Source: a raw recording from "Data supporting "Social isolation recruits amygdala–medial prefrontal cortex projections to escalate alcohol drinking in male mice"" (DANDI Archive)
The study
The authors image neurons of the basolateral amygdala or medial prefrontal cortex in male mice, before or during social isolation, in a cued two-bottle drinking task and a resident-intruder task. They ask how isolation and the amygdala-prefrontal pathway affect alcohol drinking and neural responses to alcohol and social contact.

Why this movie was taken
It is one of many recordings, here a sucrose-versus-water session before isolation. Freely moving male mouse Cohort13b-M3-2 (P280), prelimbic cortex, one-photon miniscope through a GRIN lens. GCaMP7f brightens when a neuron is active. Left: background-filtered fluorescence. Right: each pixel minus its 25th percentile in this clip (a difference, not dF/F). The clip runs 0-59.7 s in 200 frames, about 0.3 s each, every one averaging 3 raw frames. A cue light at 9.8 s (trial 27 of 30) signals about a minute of access to both bottles, so the clip ends before that minute is over. Amygdala axon terminals are stimulated optogenetically on this trial; light times are not stored. Six sucrose licks fall at 42.4-43.6 s; no water licks are recorded. The stored 8-bit movie looks band-pass filtered; motion and bleaching were not corrected for this clip. Scale is not recorded; orientation may be rotated or mirrored. The clip was not chosen for its content and may be uneventful.

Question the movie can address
Does prefrontal fluorescence change during the trial, where and when, and does any change line up with the cue or licks?

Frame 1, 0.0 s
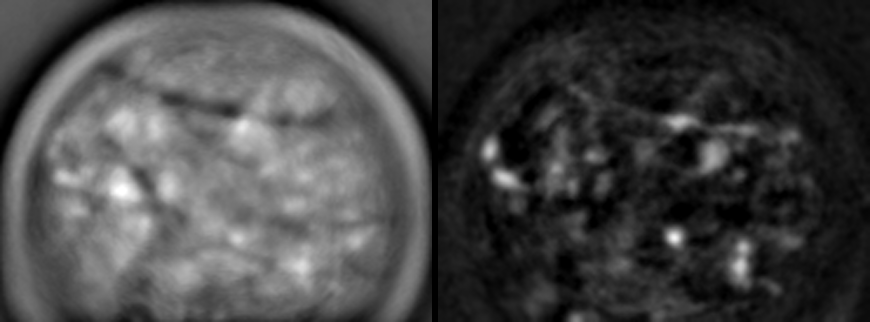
The prelimbic cortex, part of the medial prefrontal cortex, is already active before the cue, with a scattered minority of its neurons apparently carrying raised calcium. When such a neuron fires, calcium enters through voltage-gated channels and binds GCaMP7f, which brightens within a fraction of a second and fades more slowly, so each signal is a smoothed trace of recent spiking. The clearest candidate is a compact, round, soma-like spot below the middle of the field, well above its own low level in this clip; a few others lie near the tissue's edges. Broader, softer patches may be out-of-focus cells or neuropil, which one-photon imaging cannot separate cleanly.

Blood vessels cross the tissue as dark branches because haemoglobin absorbs light and they lack the indicator. Elongated signal along the upper vessel probably reflects brain movement or a change in vessel calibre rather than firing.

Prelimbic neurons receive excitatory amygdala input and, in other work, help link cues and value to action. Here the cue comes at 9.8 s and sucrose licking at 42.4 s, with amygdala terminals stimulated at an unknown time. Activity now therefore serves as a pre-cue reference, though after 26 trials this is not a naive resting state.

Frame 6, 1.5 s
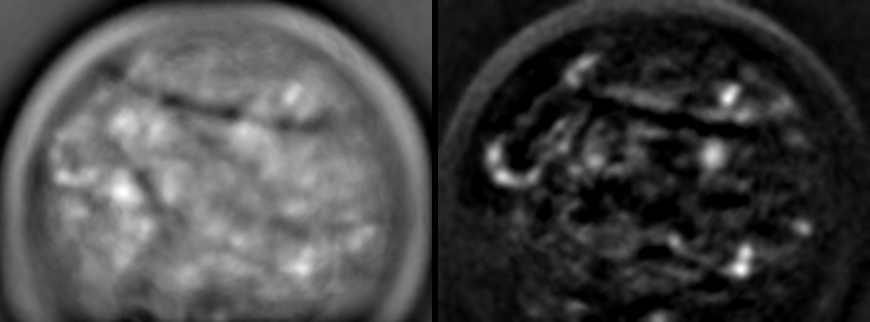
Prelimbic neurons are switching activity on at different times, still more than 8 s before the cue. One probable neuron just above the upper vessel becomes active: its compact signal emerges at about 0.6 s, is clear by 0.9 s and is strongest at 1.5 s. That climb over several frames suggests a burst or repeated spikes that keep adding calcium faster than the cell can pump it out. The lower-right source and the bright source at the left edge also rise, to a peak near 0.6 s, and a weaker far-right one climbs steadily to 1.5 s. Meanwhile the soma-like spot below the middle loses about 40% of its signal by 1.2 s and then levels off, as expected if firing slows without stopping. The rounded patch beneath the vessel stays raised, so its source may still be firing, though it could include out-of-focus cells.

At 1.5 s, paired light and dark bands along the vessel and a brighter tissue rim point to brain movement. These rises began earlier and stay compact, so movement alone explains them poorly. This turnover is probably ongoing activity, with nothing here tying it to the task.

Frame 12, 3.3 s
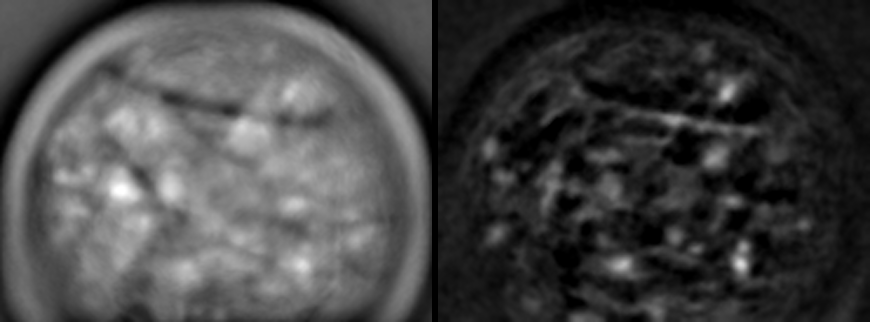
Prelimbic activity keeps passing between individual neurons, still more than 6 s before the cue. The rounded source beneath the upper vessel fades gradually through 3.3 s, so its firing has probably slowed. The neuron just above the vessel peaks near 1.8 s and then dims slowly. The source at the left edge also declines steadily from its peak near 0.6 s, losing about two thirds of its signal by 3.3 s, which fits an active cell quietening. The lower-right source stays strong to about 2.4 s, then starts to fall.

Other probable neurons become active: one right of centre flickers on at 2.7-3.0 s and is already weakening by 3.3 s, one left of centre does the same, and one below the middle appears faintly at 3.0 s and strengthens by 3.3 s. They are visible at 3.0 s, when vessel banding is weak, so movement alone is an unlikely cause. Their staggered timing argues against one shared input driving them together.

At 3.3 s the vessel's dark trace turns light, so the brain has shifted. The left-edge and lower-right sources were already fading before that shift, so their dimming is probably mostly reduced firing, sharpened by movement in this frame.

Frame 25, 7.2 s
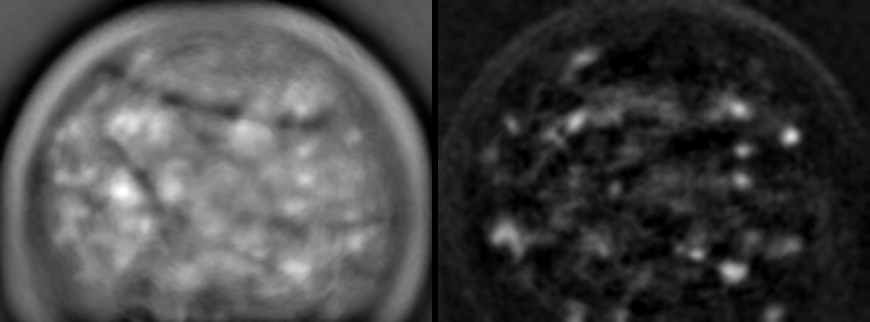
Prelimbic activity continues to turn over cell by cell, still 2.6 s before the cue. The source at the lower-left edge climbs from 3.0 to 4.2 s and then subsides only slowly; it looks broader at 7.2 s, perhaps because a neighbour joins it. On the right, a compact probable neuron appears by 4.5 s, is strongest at 5.4 s and is still raised at 7.2 s, suggesting continued or repeated spiking. Another, beneath the vessel's right end, rises from about 4.8 s and is strongest at 7.2 s. Meanwhile the brief right-of-centre source has gone by 3.6 s and the one below the middle fades to 6.0 s, consistent with slowed firing and calcium clearance.

The brain shifts repeatedly: vessel banding is strong from 3.6 to 5.7 s, eases at 6.0 s, returns at 6.3-6.6 s and vanishes at 7.2 s. Because the two newer right-sided sources persist across these positions, movement alone explains them poorly. The spots now just above the vessel and at lower right sit slightly away from earlier ones, so they may be neighbouring cells rather than renewed firing.

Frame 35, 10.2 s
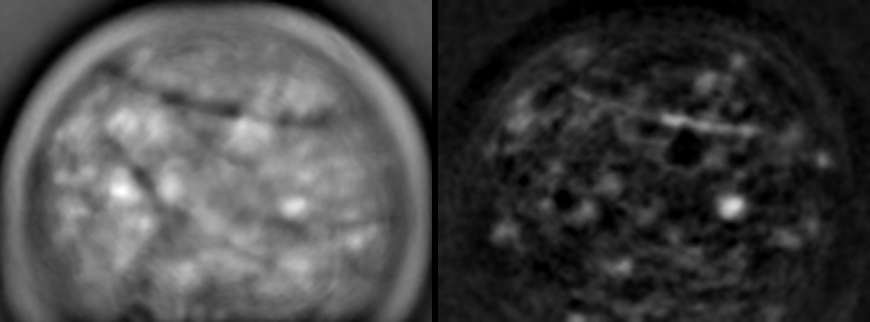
One prelimbic neuron fires strongly just before the cue, so the cue cannot have started its response. Its compact signal, right of centre, is faint at 7.8 s, clear at 8.1 s and very bright from 8.7 to 9.6 s, as expected if a burst or sustained spiking loads calcium faster than the cell clears it. It also stands out in the background-filtered view and holds its place, so movement explains it poorly. By 10.2 s it has dimmed, probably through slowed firing, though a brain shift may contribute.

Other neurons quieten meanwhile: the compact right-hand cell fades by 8.7 s, the lower-right source by 9.3 s and the lower-left one gradually, consistent with calcium clearance.

At 10.2 s, 0.4 s after the cue, no broad brightening appears, but one frame is too little to exclude a response. The vessel turning into a light line indicates that the brain moved, so the new dark spots need not mean inhibition.

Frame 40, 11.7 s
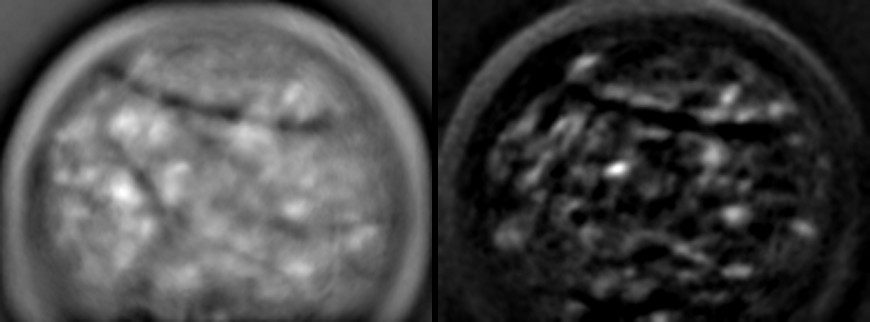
At least five separate prelimbic sources rise within about 1.3 s of the cue, but such a cluster is not unusual in this clip. The source beneath the vessel starts by 10.2 s, and one at the lower edge rises with it. A neuron left of centre follows at 10.5 s, is clear at 10.8 s and is still bright at 11.7 s, suggesting a burst or continued spiking. One above the vessel's right half emerges at 10.8-11.1 s, and a weaker far-right one at 10.8 s. They stay up at 11.4 s, when vessel banding is weak, so movement alone explains them poorly. The cue or amygdala terminal stimulation could have recruited them. Against a cue-specific response, the above-vessel, beneath-vessel and far-right sources were active at the same sites in the first 3 s of the clip, and as many sources rise together at other moments without any recorded event.

The strong pre-cue neuron fades gradually through 11.4 s, consistent with slowed firing and calcium clearance. The dark spot beneath the vessel at 10.2 s was gone by 10.5 s, favouring movement over inhibition. At 11.7 s, the dark vessel and bright rim mark another brain shift, not widespread activation.

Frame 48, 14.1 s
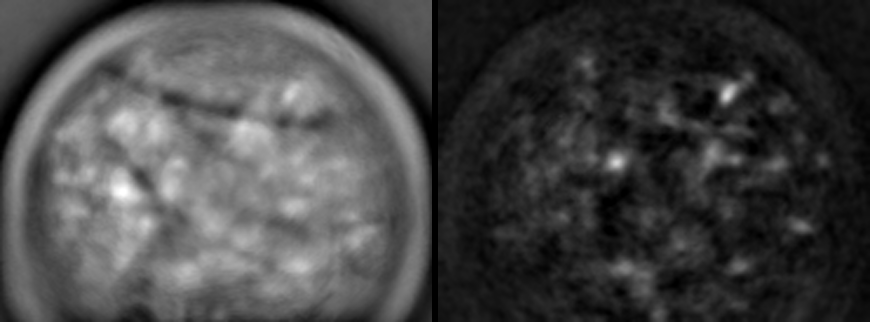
A few prelimbic neurons stay active for seconds after the cue rather than the population switching on together. The neuron left of centre remains bright until 13.8 s and dims at 14.1 s. Having been up since about 10.8 s, it probably fired repeatedly and is now slowing. The neuron above the vessel's right half is still bright at 14.1 s, so its spiking probably continues. The source beneath the vessel strengthens to about 13.2 s, gaining a downward extension that could be a dendrite or a second, out-of-focus cell, then weakens by 14.1 s. The right-of-centre source, probably the strong pre-cue neuron, has almost gone, consistent with calcium clearance.

These signals persist as vessel banding weakens at 12.6 s, returns at 12.9-13.2 s and nearly disappears by 14.1 s, whereas the rim and left-side streaks fade with the banding, marking them as mostly movement. By 4.3 s after the cue, no broad activation is evident; amygdala stimulation could sustain these few cells, but its timing is unknown.

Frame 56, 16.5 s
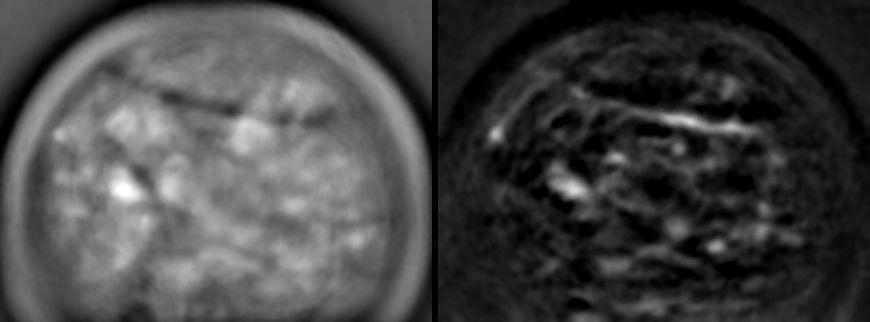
Prelimbic activity passes to another scattered set of sources about 5 s after the cue. A right-hand source rises first, by 14.4 s, and fades within about 1.5 s, as after a short burst. Between 14.4 and 15.0 s, two neighbouring sources below and right of centre appear, one compact and one softer, a compact spot beneath the vessel rises, and a broad patch strengthens beside the left-of-centre neuron. The broad patch may be an out-of-focus cell or several cells plus neuropil; it peaks at about 15.0 s. A compact probable neuron at the left edge emerges at 15.3 s and is strong by 15.6 s, suggesting burst firing.

The left-of-centre neuron stays raised but dimmer, while the one above the upper vessel fades, consistent with slowed firing and calcium clearance. Shared input, including amygdala stimulation, could explain these onsets, but so could chance turnover, since they are no denser than elsewhere in the clip.

Most of the new signals are up by 16.2 s, when vessel banding is weak. At 16.5 s the vessel's light line and dark rim mark a brain shift, yet the patch beside the short dark vessel branch nearly doubles even after allowing for that displacement, so a cell there has probably begun to fire.

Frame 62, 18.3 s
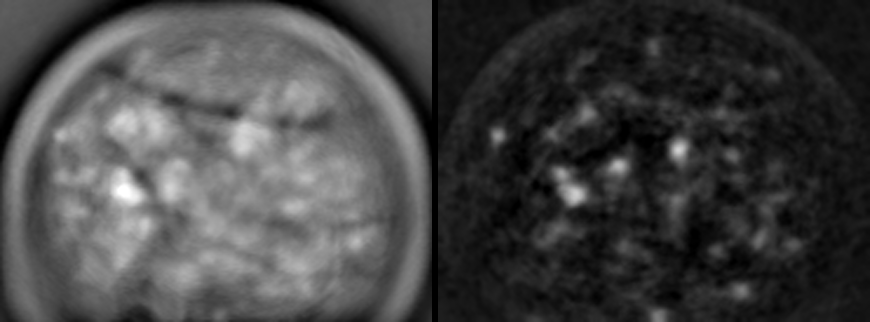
One left-side source dominates prelimbic activity before others join it about 8 s after the cue. The source beside the short dark vessel branch climbs from 16.5 s to about 17.7 s and dims by 18.3 s, consistent with repeated spiking that then slows. It strengthens while the upper vessel's light line fades, so firing rather than displacement drives it. A smaller spot is resolved beside it at 18.3 s, a probable neighbouring cell starting to fire as the first subsides.

The left-of-centre neuron becomes clearer by 18.0-18.3 s, suggesting renewed firing. The compact source beneath the vessel, which had weakened since 15.9 s, jumps at 18.3 s. Another near the lower edge appears at 18.0 s and strengthens. Meanwhile the two sources below and right of centre decline. Less movement may help reveal the newer signals, but sparse, staggered turnover still shows no population-wide response; amygdala stimulation remains an untestable cause.

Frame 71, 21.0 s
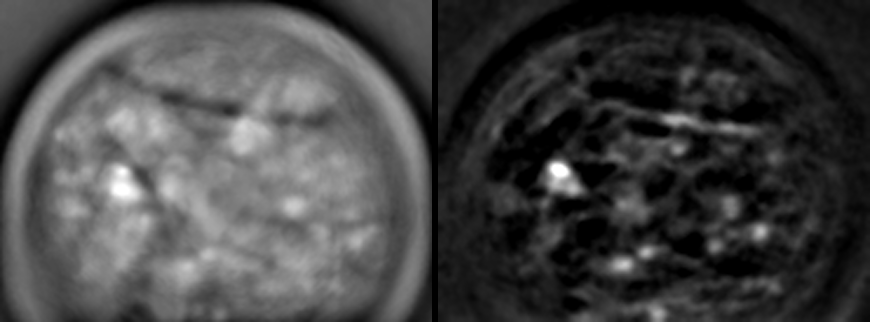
Prelimbic activity shifts to a larger, still sparse set of neurons about 9-11 s after the cue. The small left-side spot seen at 18.3 s holds level to 19.5 s, then climbs again to dominate by 20.1 s and is brightest at 21.0 s, while its partner falls by about half. Their opposite courses support two neighbouring cells, the newer one probably firing in two successive bouts.

Right of centre and toward the lower right, several compact sources emerge or strengthen between 19.2 and 20.4 s. The brightest lies where the strong pre-cue neuron fired and also stands out in the background-filtered view, so that cell is probably active again. Below the middle, one source strengthens from 19.2 s and a neighbour joins at about 20.1-20.4 s. Vessel banding is weak then, so movement alone explains these onsets poorly. Local or long-range input could link them, but amygdala stimulation cannot be tested, and licking is over 20 s away.

The left-of-centre cell and the source beneath the vessel fade gradually, consistent with slowing spikes. A diffuse patch strongest at 20.4 s may be neuropil or an out-of-focus cell. At 21.0 s, the vessel's light line and dark rim mark another brain shift; allowing for it, the right-of-centre and lower-right sources have still dimmed, so their firing has probably slowed.

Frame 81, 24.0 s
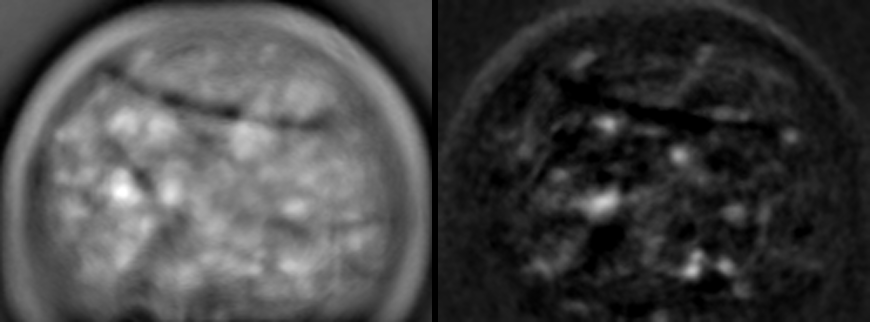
Prelimbic activity moves from the dominant left-side neuron to sources beneath the upper vessel and, by 24 s, to a new patch and a lower pair, 11-14 s after the cue. The left-side cell fades steadily from 21.0 s, losing half its signal by about 22.5 s, and is weak at 24.0 s, as expected if its firing tapers while calcium is cleared. Meanwhile the compact source beneath the vessel's right half strengthens to about 22.5-22.8 s and stays up until 23.4 s before dimming, and another beneath its left half appears at 21.6 s and persists. Both hold as the vessel changes from a light line to a dark one, so firing explains them better than movement.

The pair below the middle and the lower-right cells continue to weaken, consistent with slowed firing.

A patch left of centre and a new pair low on the right stand out at 24.0 s. They begin to rise at about 22.5-23.1 s and keep rising as the brain shifts position, so real activity is likely; the broad patch may be an out-of-focus cell or neuropil. The dark area below the patch is not secure evidence of inhibition. Licking is still 18 s away.

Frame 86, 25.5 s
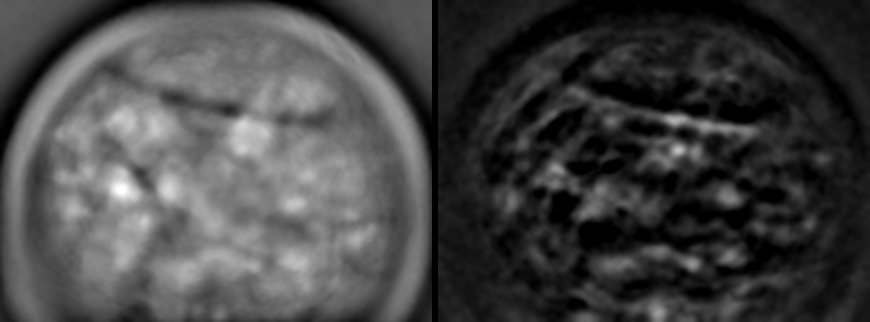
Prelimbic activity returns to the group beneath the upper vessel about 15 s after the cue, as most neighbours quieten. The compact neuron beneath the vessel's right half fades to about 24.3-24.6 s, then recovers at 24.9 s as a second source joins beside it; by 25.2 s they are resolved as two spots, probably neighbouring cells firing nearly together. Vessel banding is weak at 24.9 s, so movement alone explains this poorly. Right of centre, the site of the strong pre-cue neuron brightens briefly at 24.3-24.9 s and subsides by 25.2 s, while an adjoining source rises at 24.6 s and stays raised, so two neighbouring cells probably overlap there.

The left-of-centre patch stays clear through 24.9 s while fading, so its activity is now slowing. The lower-right pair and the source beneath the vessel's left half also decline. The dark area below the patch persists across vessel positions, which weakens movement as its sole cause; reduced activity or a filter effect remain possible.

At 25.5 s, the vessel's light line and widespread streaks mark a brain shift, not broad activation.

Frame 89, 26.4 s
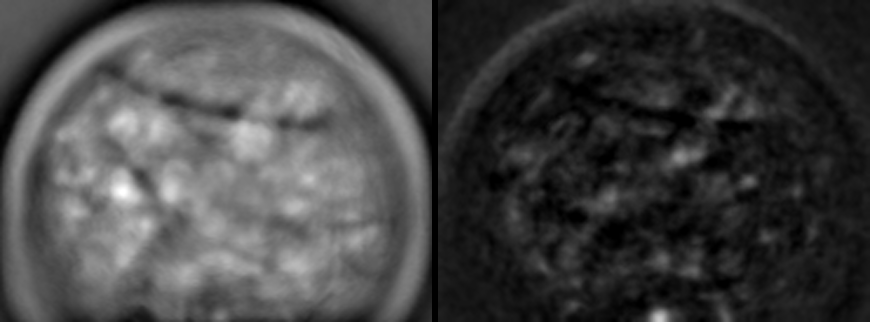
Prelimbic activity settles into a few persistent sources about 16-17 s after the cue, with no sign of a population response. The two neighbouring spots beneath the vessel's right half stay raised as the vessel passes from a light line at 25.5 s to neutral at 26.1 s and dark by 26.4 s. This strengthens the case for real, nearly simultaneous activity; their gradual dimming suggests slowing spikes and calcium clearance. A compact source at the lower edge brightens by 25.8 s and stays high, probably through continued firing, although its position near the image boundary calls for caution.

The right-of-centre source fades by 26.1 s, and the left-of-centre patch shrinks to a small remnant. The dark area below that patch loses its sharp outline at 26.1 s, further weakening an inhibitory reading. A faint oblique streak crosses the vessel at 26.1 s and persists mainly above it at 26.4 s, perhaps a dendrite or out-of-focus cells, but movement remains possible. Licking is still 16 s away.

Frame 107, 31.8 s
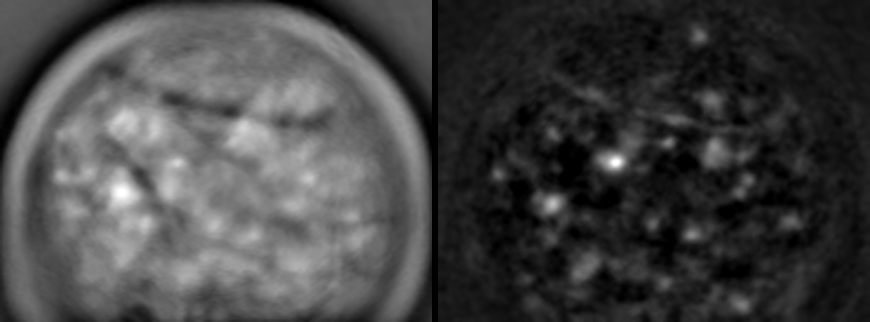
Prelimbic activity rebounds from a quiet moment into a larger, still sparse set of neurons 18-22 s after the cue. Between 27.3 and 28.2 s, three well-separated sources appear: a compact neuron left of centre, the rounded source beneath the vessel and one at the left edge. A left-side source beyond the short vessel branch follows, rising from 28.8 s; it sits apart from the two neighbouring cells that handed over at 18-20 s, which stay quiet. A right-hand source joins by 30.0 s.

The left-of-centre neuron strengthens to about 30.6 s, stays bright at 31.8 s and stands out in the background-filtered view, so it is probably firing repeatedly. It holds through strong vessel banding at 28.2 s, weaker banding at 30.0 s and a light vessel line at 31.8 s, so movement explains it poorly. The rounded source instead pulses, peaking at 28.2 s, dipping by 29.4 s and peaking again at 30.6 s. It occupies the same site as the rounded source of the first seconds and of 10-15 s, so one cell, or a tight group, is probably recruited repeatedly.

The earlier pair beneath the vessel and the lower-edge source fade, consistent with slowed firing. Shared input, perhaps tied to the animal's movement or to amygdala stimulation, could explain the clustered onsets, but chance remains possible. Licking is still over 10 s away.

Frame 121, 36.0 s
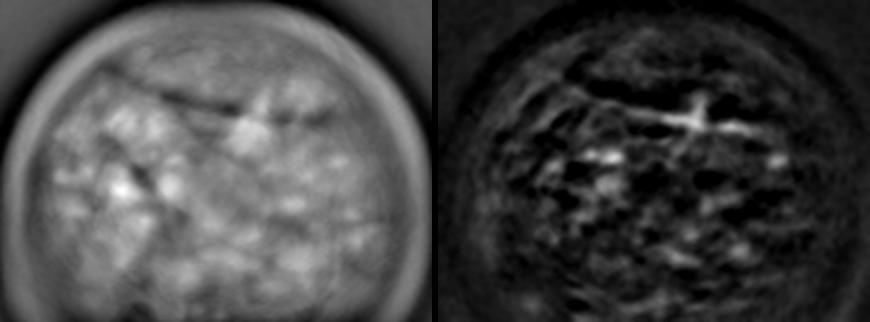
Prelimbic activity narrows to the left-of-centre neuron and a probable neighbour 22-26 s after the cue, while most sources in the recent cluster quieten. The neuron stays very bright to 33.3 s, then dims gradually, as expected when firing slows and calcium is cleared. A second spot on its left side is faint at 33.3 s, strengthens by 34.5 s and is resolved as separate by 35.4 s, so a neighbouring cell probably joins, though a bright process of the same neuron is possible. A softer patch below them appears at 34.5 s and persists, perhaps an out-of-focus cell or neuropil.

The source beneath the vessel's right half peaks at 32.4 s and fades by 33.9 s, and the source beyond the short vessel branch also declines, probably through reduced firing. On the right, another source rises from 34.8 to 35.7 s.

By 36.0 s, the vessel's light line and widespread dark patches mark a strong brain shift, not broad excitation or inhibition. The spur crossing the vessel appears at 34.8-35.1 s, when the brain has barely moved, so it is probably a real cell or dendrite.

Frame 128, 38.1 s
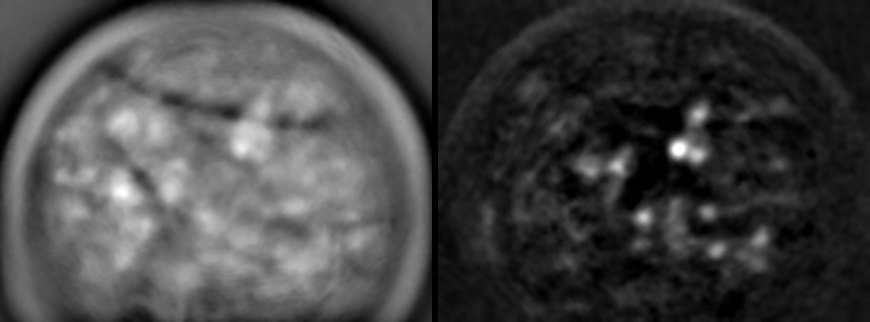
Prelimbic activity moves into a new set of neurons 4-6 s before the first sucrose lick. A compact neuron right of centre, below the vessel, appears by 36.3 s, is very bright at 36.6 s and then dims steadily to 38.1 s. This fast rise and slower fall fits a brief burst followed by calcium clearance. Two adjoining spots beneath the vessel's right half activate in sequence: the right one is visible at 36.3 s and both are bright by 37.2 s. The right then fades while the left stays high, so they are probably separate cells. Weaker sources below centre and at lower right strengthen from 37.2-37.5 s.

The vessel banding has vanished by 37.2 s but the spur above it remains as a compact signal, as a real cell or dendrite would. The left-of-centre group persists weakly. The dark zone around the bright pair may be a filter effect, not inhibition. Approach to the bottle or amygdala stimulation could contribute, but neither can be tested, and similar turnover occurred earlier.

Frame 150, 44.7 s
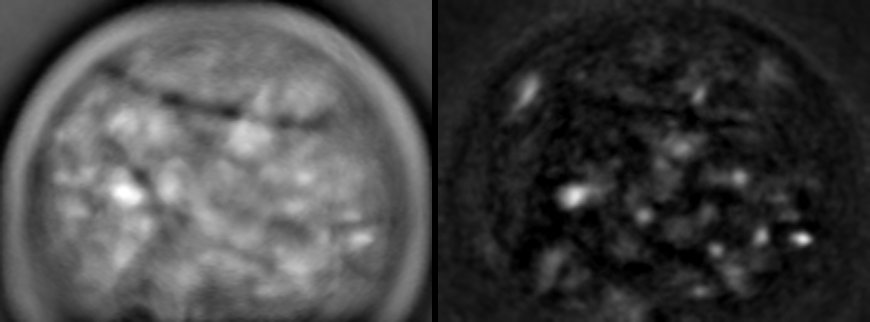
A scattered group of prelimbic neurons is active in the approach to licking and rises again around the first sucrose lick, without a population-wide response. The below-centre neuron, a compact cell at lower right, the far-lower-right source and an upper-left patch are all up by about 39-40 s. All four weaken by 41.7-42.0 s, then climb again from about 42.0-42.6 s and stay high through the licks (42.4-43.6 s). The far-lower-right source peaks at about 43.8 s; the below-centre neuron halves by 44.4 s. Brain position is nearly constant during the second rise, so movement explains it poorly. Because some cells start just before the first lick and all were active earlier, sucrose contact alone cannot explain the group; approach, expectation or licking movements could, and so could chance, since as many sources rise together at other times.

The right-hand neighbour that burst at 36.6 s bursts again at 40.5-41.1 s, together with a second cell to its right, and both decay through the licks. The left-side source beside the short vessel branch starts to rise at about 43.2-43.5 s, as licking ends, and is strong at 44.7 s; taste, reward or chance could underlie it.

The pair beneath the vessel fades by 41.4 s. The streaks and light vessel line mark a brain shift that begins at about 41.4-41.7 s, before the first lick, so it fits a posture change or approach better than licking itself.

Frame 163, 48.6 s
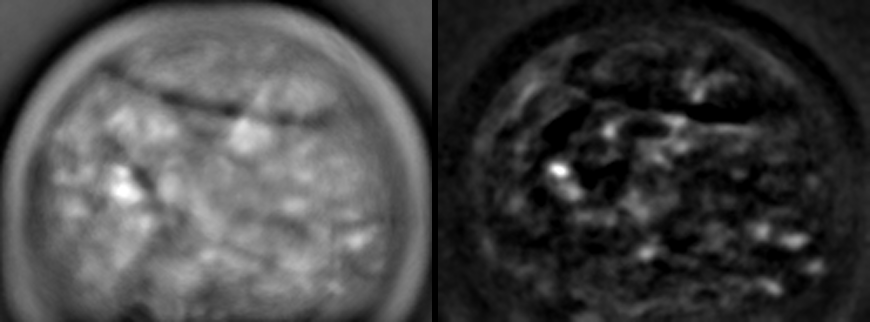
Prelimbic activity passes between two adjoining left-side neurons 1-5 s after the last sucrose lick, still without population-wide recruitment. The source beside the short vessel branch rises further to 45.3-45.9 s, about 2 s after licking, then fades steadily, as expected when firing slows and calcium is cleared. Its smaller neighbour is first distinct at 47.4 s and outshines it by 48.0 s, when vessel banding is weak, so a shift alone is an unlikely cause. The same handover occurred at 18-20 s, long before licking, so sucrose is not needed for it; local connections or shared input could link the cells.

The source above the vessel brightens at 45.3 s and gains an adjoining arm by 46.8 s, perhaps a dendrite or another cell. Others emerge near the lower centre by 47.4 s and beneath the vessel's left half by 48.0 s, while the far-lower-right and right-hand sources weaken.

At 48.6 s, the sharp dark areas around the vessel mark brain movement, not inhibition.

